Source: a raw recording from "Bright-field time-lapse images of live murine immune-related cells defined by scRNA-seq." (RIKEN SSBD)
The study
The depositors filmed single live mouse cells in bright field (Nikon Ti2-E, 20x objective), then isolated each with an automated cell picker and profiled it by single-cell RNA sequencing, which gave its type. One set covers three cell lines (T cell, leukemia, hematopoietic progenitor); the other covers primary peripheral blood mononuclear cells (CD4+ T, CD8+ T and B cells).

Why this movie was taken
It is one of many recordings in a collection pairing each cell's images with a sequencing-based type, and was not chosen for any event. It shows one primary CD4+ T cell. There is no fluorescent marker; grey levels are optical contrast and depend on focus. Single panel, one focal plane, 30 frames 1 min apart, 0 to 29 min, no printed clock or scale bar. The field is 32 x 32 µm, enlarged 4x (bicubic) from 100 x 100 pixels, 0.08 µm per pixel as shown, with fixed contrast and no averaging or dropped frames. The crop appears re-centred on the cell in each frame (inferred), so travel cannot be read and other objects may shift with the crop. Any other cell in view is of unknown type. No treatment or control is recorded; medium, temperature and substrate are unknown.

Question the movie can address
What do the cell's outline, shape and visible texture do over 29 min, if anything?

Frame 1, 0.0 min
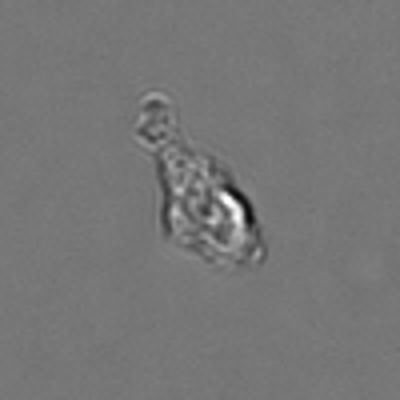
This CD4+ T cell is polarized rather than resting as a sphere. It stretches about 16 µm from end to end: a body roughly 7 µm wide tapers through a granular neck to a rounded knob about 3 µm across. A circulating naive T cell is usually round, with a nucleus filling most of its volume and only a thin rim of cytoplasm. When such cells polarize, work elsewhere shows that Rac-driven branched actin pushes out a lamellipodium at the front, while RhoA and myosin II contract the rear into a uropod, which gathers ERM-linked adhesion receptors, the centrosome and many organelles.

The knob and neck fit a uropod, and the low, uneven fringe at the opposite, broad end fits a leading edge. That orientation is a guess, because the re-centred crop hides travel; the knob could also be a bleb, a fragment or a small attached neighbour. The strong refractile arc along one flank of the body suggests a thick, steeply curved part of the cell, probably over the nucleus, and the small grains in the neck are probably vesicles and mitochondria.

The coming half hour, with no recorded stimulus, tests whether this polarity is held, remodelled or lost, and whether the knob belongs to the cell.

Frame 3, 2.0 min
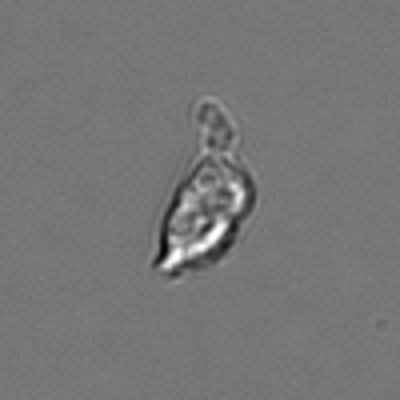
The T cell keeps its polarity but rebuilds its broad end within two minutes, which points to an active actomyosin cortex. The knob stays attached while the long axis swings by roughly 50°. At 1 min a granular stalk joins knob to body, and by 2 min the knob has lengthened to about 4 µm behind a tight neck. Against a background pattern fixed to the microscope, the cell is displaced about 12 and then 16 µm, away from the knob, and the knob comes with it. That makes it an appendage of this cell, probably a trailing uropod, rather than loose debris. Crawling would give this, but so would medium flow or stage drift: round, unpolarized CD4+ cells from the same collection shift at 6-11 µm/min in nearly the same direction.

At the other end, a faint veil at 1 min fits a thin lamella. By 2 min it is gone, leaving a steep, compact edge with one sharp corner and a notch in the flank. Probably Rac-driven protrusions collapse and restart there, which could let the cell turn; the corner may be a new protrusion or a point of adhesion. A focus shift could sharpen edges but would not swing the axis.

The refractile arc moves from flank to end and then splits, so it marks steep edges rather than reliably locating the nucleus, as I suggested earlier.

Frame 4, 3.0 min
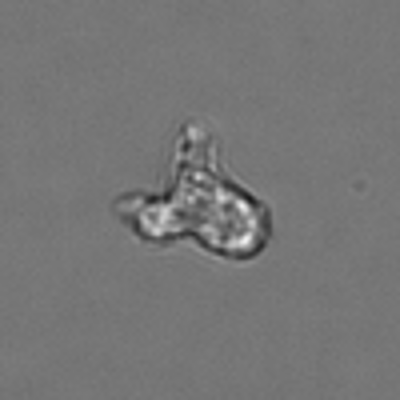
The T cell has broken its simple two-ended shape within one minute and is now three-lobed, so its front is probably being renegotiated. The sharp corner of the broad end appears to have grown into a blunt arm about 5 µm long with a faint, thin tip. The bulge on the opposite flank has rounded into a larger lobe, and a concave waist lies between them. This fits two competing protrusions, each probably pushed by branched actin while contractile cortex draws in the membrane between. In other migrating leukocytes, such splitting often ends with one branch retracting as the cell turns. The larger lobe may hold the nucleus, but nothing here marks it.

The presumed uropod has shortened, and its tight neck has opened into a broad, granular base continuous with the body. That strengthens the case that it belongs to this cell, and suggests that constriction there relaxed. With one-minute gaps, matching the lobes to earlier structures remains an inference.

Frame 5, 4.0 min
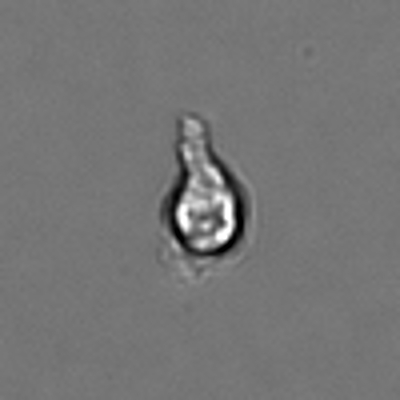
The T cell has resolved its competing lobes within one minute and returned to a single axis, so the three-lobed shape was transient. The blunt arm and the opposite lobe are gone, leaving a compact body about 6 µm wide that tapers into a tail about 2 µm wide. The tail persists roughly where the presumed uropod stood, supporting a stable rear while the front reorganizes, although its identity across the gap is inferred.

Cortical actomyosin contraction probably drew both lobes inward and narrowed the broad tail base. The cell's projected area shrinks and its rim becomes much more refractile, which fits a rounder, thicker body, although a focus shift could add contrast. A faint pointed fringe extends about 2 µm beyond the broad end; it may be a new lamella opposite the tail, so a restarted front, or retracting membrane. The cell is displaced another 12 µm or so with the tail trailing, so the fringe is on the leading side, as a front should be. Whether the cell crawls there or is carried is not established.

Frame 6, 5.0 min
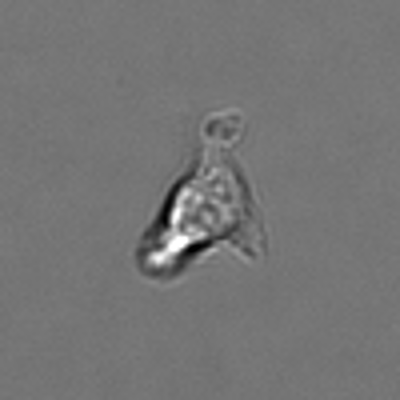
The T cell splits its broad end again within a minute, now into two unlike protrusions. From one side it pushes a thick, blunt arm about 4 µm long and 3.5 µm wide; from the other it spreads a thin, pointed veil 2-3 µm long, with a concave edge between them. The veil fits a flat lamella held near the surface, probably by branched actin. The refractile, blurred arm is probably a thicker pseudopod raised off the plane, or a pressure-driven bleb; a missed minute of growth cannot distinguish them. The repeat of the 3 min split suggests that this cell makes and withdraws rival fronts rather than committing to one.

The opposite tail persists but remodels: its stalk narrows to about 1.3 µm and ends in a 3 µm knob again, so the presumed uropod neck probably re-constricted. The knob's contrast has reversed, which may be a change in height or focus rather than contents. The body flattens and shows more grains, consistent with the cell spreading from its compact 4 min state.

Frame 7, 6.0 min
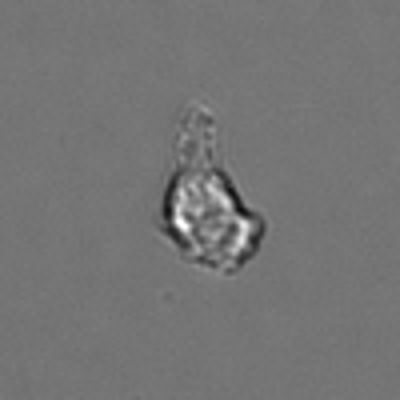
The T cell withdraws its larger rival front and consolidates around one body, completing a second split-and-resolve cycle. The thick arm, about 4 µm long a minute ago, is gone, leaving only a tiny point on that flank. The thin veil is also gone, but on its side the body now carries a blunt, steep-edged shoulder about 2 µm high. Cortical actomyosin probably pulled the arm in, while the veil may have thickened into the shoulder or retracted beside a new bulge. Such quick loss fits a weakly anchored arm, but cannot separate pseudopod from bleb.

The presumed uropod changes shape again: the narrow stalk and knob give way to a granular column about 5 µm long and 3 µm wide, without a neck. Its base probably relaxed, letting cytoplasm and small organelles spread through it, as at 3 min. Its low contrast beside the body's strong rim suggests a thinner appendage. The rear thus remodels too, while the tail-to-body axis persists.

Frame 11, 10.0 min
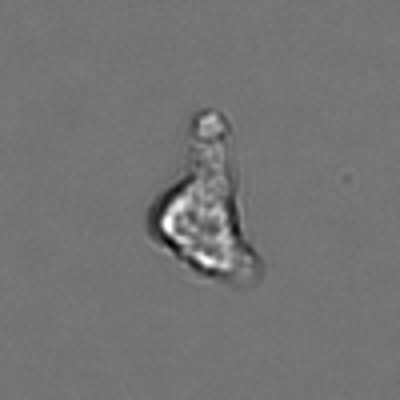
The T cell spends most of this interval working one front rather than splitting it. By 7 min it stretches from about 13.5 to 16 µm and flattens, driving an angular extension from the end opposite the tail, probably through branched actin. By 8 min it has shortened to about 14 µm, with a thick, strongly refractile tip that fits a rounded or raised protrusion, though focus may exaggerate it. At 9 min only a short point and a side corner remain, probably from cortical contraction. At 10 min the front divides again, into a steep flank bulge and a faint, low foot that is probably a new lamella. Rival fronts are therefore intermittent, not constant.

The tail knob returns by 7 min and persists, so its absence at 6 min was brief or a matter of height. It bends from side to side before realigning, which suggests a flexible uropod. It is not anchored in one place: the whole cell is displaced about 9-16 µm each minute, close to its own length and roughly along its axis, with the knob trailing. Active crawling and passive carriage would both give this.

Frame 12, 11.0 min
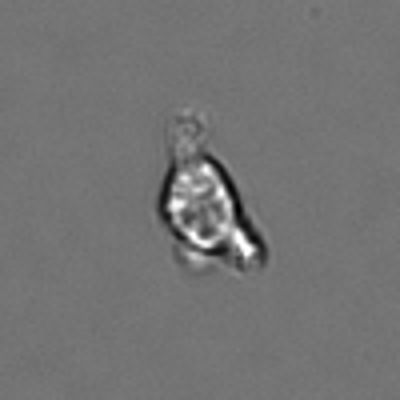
The T cell trades one rival front for another while pulling its body into a compact oval about 8 by 6.5 µm. The steep flank bulge of a minute ago is gone, probably drawn in by cortical contraction. The faint, low foot has given way to a thick, strongly refractile arm about 4 µm long in roughly the same place. If they are the same structure, cytoplasm probably filled a thin lamella, although the arm could be a new pseudopod or bleb. Beside it, a faint veil 1.5-2 µm deep now extends from the broad end, probably a fresh branched-actin lamella, so the front is split again.

The presumed uropod shortens from about 5.5 to under 4 µm as the rear of the body broadens to meet it, so part of the stalk has probably been taken up into the body. Its knob fades to a faint, granular outline. It may have flattened or left the focal plane; loss of contents is not shown.

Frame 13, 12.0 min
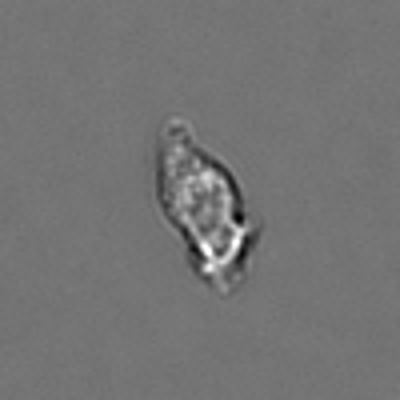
The T cell resolves its split front within a minute and re-forms a single spindle, about 14.5 µm long, along the tail-to-front axis. The thick, refractile arm is gone. Where it and the veil stood apart, the body now tapers to one wedge, fringed by a faint, uneven skirt about 2 µm deep. The arm was probably drawn in by cortical contraction or merged with the veil as cytoplasm moved forward between them; the small spike left on its flank fits a retraction remnant or a folded edge of lamella. The sharp V marks where the thick body meets this thinner skirt.

The presumed uropod's stalk has merged into a broad, granular rear, leaving a knob only about 2 µm wide on the body. This extends the shortening seen at 11 min and supports continuity of cytoplasm through the tail. The weaker rim elsewhere suggests that the compact body has flattened, though focus could contribute.

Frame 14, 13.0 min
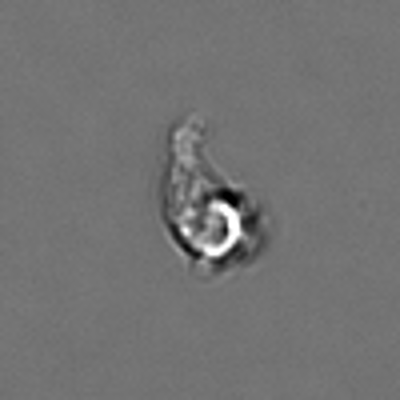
The T cell gathers its bulk into a thick, rounded front and draws its rear back out into a long tail, reversing the spindle of a minute ago. The wedge-shaped end has become a strongly refractile dome about 6 µm across, while the broad, granular rear narrows to roughly 2 µm over a tail about 6 µm long. Actomyosin contraction along the rear probably squeezed cytoplasm forward, and the nucleus may have moved with it. The dome is about the right size to hold it, but nothing marks it; a front lifting off the surface, or a focus shift, could also raise its contrast.

Around the dome, the uneven skirt now forms a shallow fan 1.5-2 µm deep, which fits a branched-actin lamella spreading along a broader front, turned partly toward one flank. The tail stays granular and continuous with the body, so organelles probably remain in the presumed uropod. Its knob is now only a faint tip, with no tight neck.

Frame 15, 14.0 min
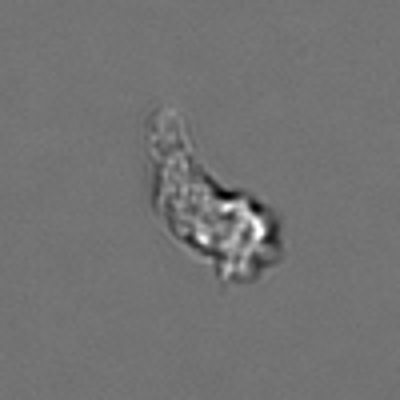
The T cell spreads its thick, domed front into a flatter, bent body and lengthens from roughly 13.5 to 15.5 µm. The near-continuous refractile ring of the dome breaks into short segments, and grains now show through much of the cell. Cortical tension probably eased, letting cytoplasm spread back toward the tail, whose base has widened. A focus change may contribute, but cannot explain the new outline. The dome's loss within a minute weakens my suggestion that its curvature outlined the nucleus.

At the front, the shallow fan gives way to two small, uneven lobes, the larger about 3 µm wide and 2 µm deep. They fit lamellar ruffles or short pseudopods, probably built by branched actin on a front that is again splitting. The presumed uropod regains a faint, granular terminal lobe about 2.5-3 µm wide beyond a slight waist. Its return without a tight neck suggests cytoplasm remains continuous into the rear, and the tail-to-front polarity persists.

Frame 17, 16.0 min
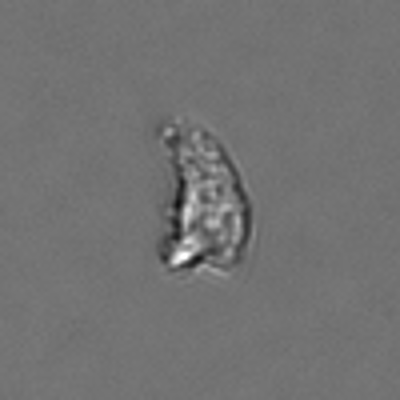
The T cell first gathers its body while keeping its tail, then re-spreads as a bent wedge with its front turned toward the opposite flank. At 15 min both front lobes are gone and the body is an oval about 8.5 by 6.5 µm with a nearly complete refractile rim, probably from cortical contraction. With its stalk and knob the whole cell is still about 15 µm long, so this is not a rounding-up. A faint veil about 2 µm deep on one front flank fits a thin lamella. By 16 min that veil is lost, and a thick, refractile arm about 3 µm long projects from the other front corner, separated by a notch from a low edge. This fits a new pseudopod or bleb replacing the earlier front, with the long axis swinging by roughly 25°.

The rear follows: the distinct stalk and knob of 15 min merge into a broad, granular tail as the cell shortens to about 12-13 µm. Only a bead about 1.5 µm wide remains at one rear corner, probably the uropod tip. Cytoplasm and organelles have probably spread back into the rear as its neck relaxed, so the tail end persists while its shape does not.

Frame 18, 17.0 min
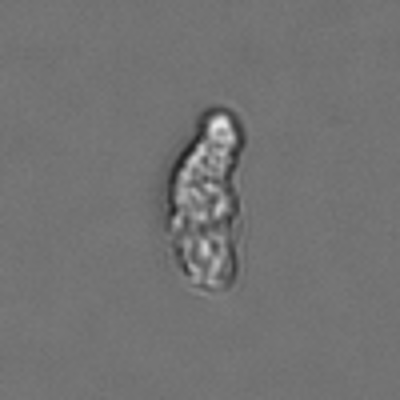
The T cell lengthens and straightens from a bent wedge of about 12 µm to a column about 15 µm long and 5 µm wide, so the pulling-in at 16 min was brief. The thick front arm is gone and the notch beside it has filled, leaving one rounded, granular lobe about 4.5 µm wide with almost no lamella. Cortical contraction probably drew the arm in while cytoplasm advanced beside it. A shallow constriction marks the lobe's base, and a small bead on the flank there may be an arm remnant.

The tail end changes more unexpectedly: the broad, faint rear and its corner bead give way to a blunt, strongly refractile cap about 3.5 µm wide. A uropod rounding up and lifting off the surface would look like this, but so would a new protrusion there. The former front is now the fainter end, though a tilt or focus change could swap the contrast. The cell is still displaced about 16 µm toward that fainter end, so the cap trails; position favours a rear, while shape and contrast no longer single it out.

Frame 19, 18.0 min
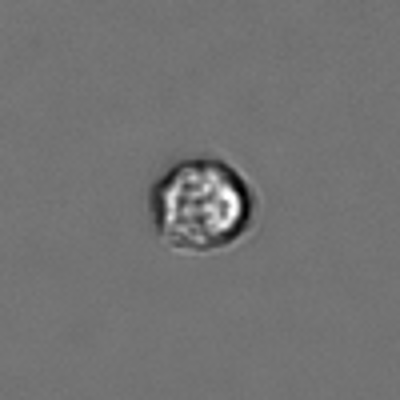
The T cell collapses its whole column into a near-sphere within a minute, losing both ends for the first time in the movie. Its length falls from about 15 to 7.5-8 µm, and neither the refractile cap nor the fainter lobe remains. Earlier contractions took in one front or shortened the tail; this one probably reflects tension across the whole cortex, perhaps after adhesions let go. The smaller footprint and the thick, strongly refractile rim fit a taller, rounder cell. A column tipped up and seen end-on would look similar.

The rounding is not quite complete: one lower flank keeps a weak rim, a granular patch and a blunt corner, possibly a remnant of the absorbed lobe or a low, still-attached edge. Membrane from the lost extensions is probably stored in folds, ready for re-spreading. My earlier reading of a stable tail now looks too strong: no uropod is visible here, although hidden molecular polarity could survive.

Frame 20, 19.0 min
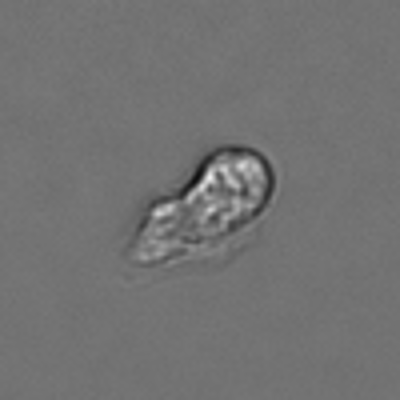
The T cell re-extends from its near-sphere within a minute, so the collapse was a reversible contraction and not a lasting return to a resting, round state. It lengthens from about 8 to 14 µm, keeping one rounded end about 6 µm across and sending out a granular, tapering lobe about 5 µm long. The lobe emerges on the side where the weak-rimmed, granular corner lay at 18 min, supporting a soft or still-attached site there. Cortical tension probably eased locally, letting cytoplasm and organelles flow out while folded membrane opened; a tipped-up column lying down again would also fit, since the length is close to that at 17 min.

A faint veil 1-2.5 µm deep now runs along one flank of lobe and body, probably a branched-actin lamella spreading sideways. The thinner, broken rim fits a flatter cell. A notch marks the lobe's base, but whether this is a new front or the returning uropod is unclear, so polarity is restored in shape only.

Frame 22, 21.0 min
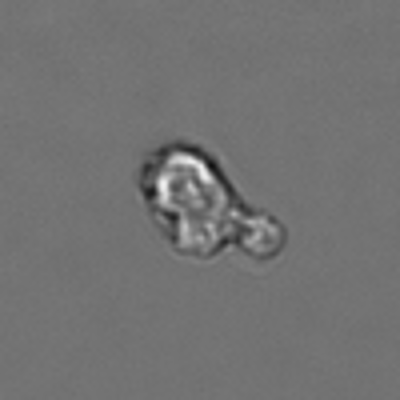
The T cell takes in one extension by 20 min and then, in the next minute, swings its body to the other side of what is probably the same appendage. At 20 min the tapering lobe has shortened to a faint, granular appendage about 4 µm long, and the body has rounded to about 8 µm; the sideways veil has dwindled to a short strip on the far flank. Cortical contraction probably drove cytoplasm back into the body while the lamella folded or retracted.

By 21 min a 3.5 µm knob on a narrow neck projects from the opposite side of the body. Against the fixed background pattern the cell has been displaced about 7.5 µm against its usual course, toward the side that bore the appendage, and the knob lies within about 2.5 µm of where the appendage stood. Probably the appendage held its place, perhaps by adhesion, while the body moved past it and left it trailing as a knob. A chance overlap with a new bleb or pseudopod from near the veil strip remains possible. The rough, beaded crescent about 1.5 µm deep on the advancing side may be wrinkled membrane or small ruffles. Shape alone therefore cannot identify the rear, and a structure that seems to change sides may have stayed put while the cell turned.

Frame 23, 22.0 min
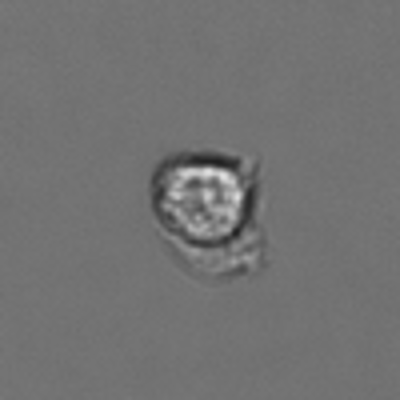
The T cell contracts into a rounded body again but keeps a low, spread margin, so this is a less complete collapse than at 18 min. The 14 µm, knobbed shape becomes a body about 8.5 by 7.5 µm with a nearly continuous, steep rim, which fits cortical actomyosin tension drawing cytoplasm back into a thicker cell. The knob and its neck are gone, and the beaded crescent has smoothed out, as a wrinkled remnant would if its membrane were taken up.

A thin veil up to 3 µm deep now skirts the side where the small lobe and knob stood. Its smooth part is probably a branched-actin lamella; its grainy corner may be the flattened knob, still holding a few organelles. A knob that sinks into a spreading edge fits a bleb or pseudopod at least as well as a uropod. The 2 µm spike on another flank is probably a retraction fibre or lamellar fold.

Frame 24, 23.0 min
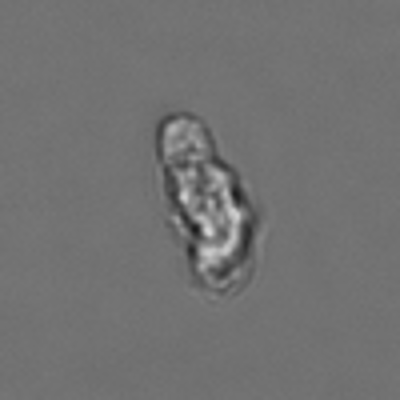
The T cell re-extends from its rounded state within a minute, lengthening from about 8.5 to 15 µm and narrowing to about 6 µm. A smooth, blunt lobe about 4 µm wide and long now protrudes opposite the side that carried the veil. It has no visible lamella at its tip and meets the body at a shallow constriction, much like the lobe at 17 min. Its fine grain and weaker rim suggest a thinner region.

At the other end, the veil shrinks to a skirt about 1-1.5 µm deep and its grainy corner is no longer distinct, probably as the body advanced over it or the lamella retracted. The cell is displaced about 15 µm toward this skirted end, so the smooth lobe trails. It may be a rear drawn out or re-forming as the body moves ahead, or a bleb squeezed out by cortical contraction; a leading sheet is less likely. If flow carries the cell, a trailing position alone does not prove a uropod. The lobe arose where the rim was steep, not at the low margin, so the soft-site explanation at 19 min does not apply generally, unless the cell turned between frames.

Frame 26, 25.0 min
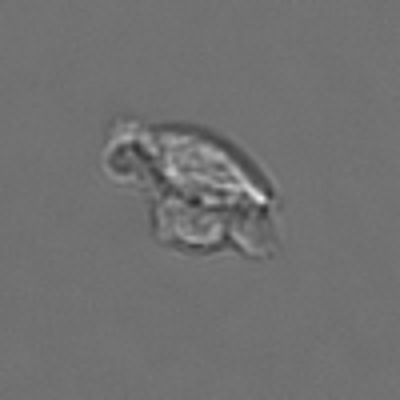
The T cell turns from a near-straight column into its broadest shape yet, as spreading along one flank gives way to several separate extensions. At 24 min it shortens to about 12.5 µm and the smooth lobe bends into a hook. The hook's outer edge continues as a thin sheet along one flank, ending in a ragged, grainy patch about 3 µm across. A lobe merging into a sheet is harder to explain as a simple bleb and may mean that the lobe flattens into lamella. The patch could be a retracting fringe or a small tail holding organelles.

By 25 min that flank is probably the smooth, bowed edge of a body about 11 µm long, perhaps held taut by cortical actomyosin. From the opposite flank the cell extends a grainy lobe about 5.5 µm wide and, across a notch, a thin triangular veil that is probably lamella. Its footprint grows by roughly 30% and its contrast falls by about half, which fits flattening, although a focus shift probably contributes. A 3 µm knob, perhaps the pinched or raised remnant of the hook, sits at one end. Lobe and veil both lie on the side toward which the cell is displaced, about 15 µm in this minute, so they fit a split front; the knob trails beside it but is not clearly a uropod.

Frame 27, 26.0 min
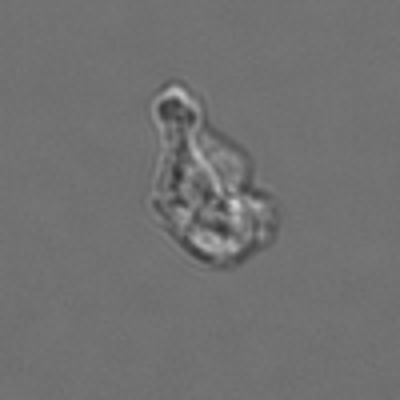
The T cell draws its branched shape back toward one long axis and regains a body-neck-knob form, lengthening from about 11 to 15 µm. The grainy lobe and triangular veil are no longer separate: most of the bulk lies in a rounded, granular end, with a small side lobe about 2 µm deep that may be their remnant. Cortical contraction probably merged them with the body.

From that end a granular column tapers to a knob about 3.5 µm wide. This may be the 25 min knob, now on a drawn-out stalk with the axis swung by roughly 50°. Cytoplasm appears continuous through the stalk, and the shape again resembles a uropod, but earlier knobs came and went on different sides, so its identity is unproven.

Beside the stalk, a smooth, faint flap about 3 µm wide lies along one flank. Its low contrast fits a thin lamella, probably supported by branched actin, and the sharp line along its base is probably the edge of the thicker column. Spreading thus continues sideways despite the restored axis.

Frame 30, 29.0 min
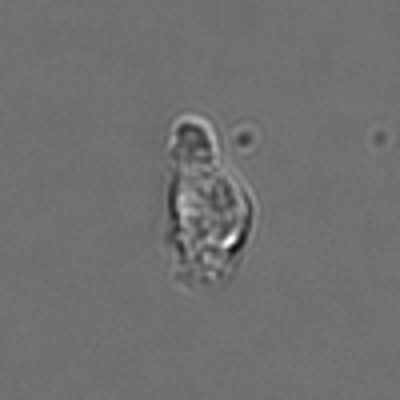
The T cell ends the movie elongated but still remodelling. By 27 min it shortens from about 15 to 12 µm, its flap folds or retracts to a bright edge ending in a bead, and the knob bends sideways, probably under cortical tension. By 28 min the knob merges into a broad, granular lobe, while a faint, grainy protrusion about 3 µm deep spreads from the opposite end, probably a low actin-driven front. At 29 min the cell is about 14.5 µm long, with a smooth cap about 3.5 µm wide on one end and a ragged, granular edge on the other.

The cell is displaced about 13, 10 and 13 µm in these three minutes with the grainy end leading, so the cap is at the rear and fits a uropod. A small particle keeps its place in the background pattern as the cell passes, so the particle is not what drifts. The rate matches naive T cells crawling on ICAM-1, about 14 µm/min (PMC10562802). Yet round, unpolarized CD4+ cells from the same collection shift at 6-11 µm/min in nearly the same direction, so medium flow or drift may carry this cell and crawling is not shown. Across the half hour, rapid remodelling persists; no resting round state does.

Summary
This CD4+ T cell remodels its shape throughout, probably by balancing branched-actin protrusion against actomyosin contraction. From 0 to 16 min it mostly keeps a granular tail, often knobbed, on one side while the opposite end changes. That end splits into rival lobes or veils at 3, 5, 10-11 and 14 min, and each split is resolved within a minute or two. The tail fits a uropod: it narrows, broadens and re-forms, and it trails as the cell is displaced about 9-17 µm per minute.

At 17 min the contrast of the two ends reverses. At 18 min the cell contracts to a near-sphere about 8 µm across, then re-extends to 14 µm by 19 min. From 19 to 25 min lobes, knobs and thin veils appear on changing sides, with one backward displacement at 20-21 min, a partial rounding at 22 min and the broadest footprint at 25 min. A body-neck-knob axis returns at 26 min. The cell ends at 29 min about 14.5 µm long, with a smooth trailing cap opposite a ragged, granular edge. The molecular causes are inferred, since nothing is labelled.

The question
The movie answers the question clearly for outline and shape, but only partly for texture. The T cell changes outline in nearly every one-minute interval, alternating between about 8 and 16 µm in length; three other CD4+ cells from the collection stay nearly round, about 8-10 µm across. The tailed shapes at 0, 6 and 14 min, the near-sphere at 18 min, the displaced knob at 21 min and the capped column at 29 min show this best. Grains become more visible when the cell looks flattened or extended, and the refractile rim strengthens when it rounds, but focus also affects both, notably from 25 min, when contrast falls by about half. The nucleus and organelles cannot be identified, and one-minute gaps leave the matching of lobes uncertain.

Travel can be partly recovered, because a background pattern fixed to the microscope shows through the re-centring. The cell is displaced by about 12.6 µm/min on average, some 345 µm in all and nearly straight. That is a crawling speed for T cells (PMC10562802), but it does not show crawling: round CD4+ cells on another plate shift at 4-11 µm/min in a similar direction, so flow or stage drift may contribute.

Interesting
1. The cell repeatedly splits its front and then resolves it. This could be protrusions competing for a limited pool of actin, polarity signals or membrane; competition for actin is how one model of amoeboid cells treats it (PMC12088397). The pattern is fairly certain, the mechanism is not. Imaging an actin reporter and a Rac sensor every few seconds, with and without Arp2/3 inhibition, would test it.

2. Extensions change sides more after the 18 min rounding, so whole-cell contraction may reset polarity. Part of this may be the cell turning: at 20-21 min the body is displaced about 7.5 µm backward, and the new knob lies where the old appendage stood, as if it adhered while the body moved past. Confidence is low, since each is one event. Three-dimensional imaging with ezrin and myosin reporters and adhesion imaging, plus mild ROCK inhibition, would show whether rear identity survives rounding.

3. The cell is motile in shape without a recorded stimulus, unlike the round CD4+ cells compared. It may be activated or memory-like, or responding to the substrate or medium. Remodelling is certain, active travel and cell state are not. Tracking it beside fixed beads on the dish and suspended beads in the medium would separate crawling from drift; the cell's paired transcriptome (Sell, Cd44, Ccr7) and different coatings would test its state.

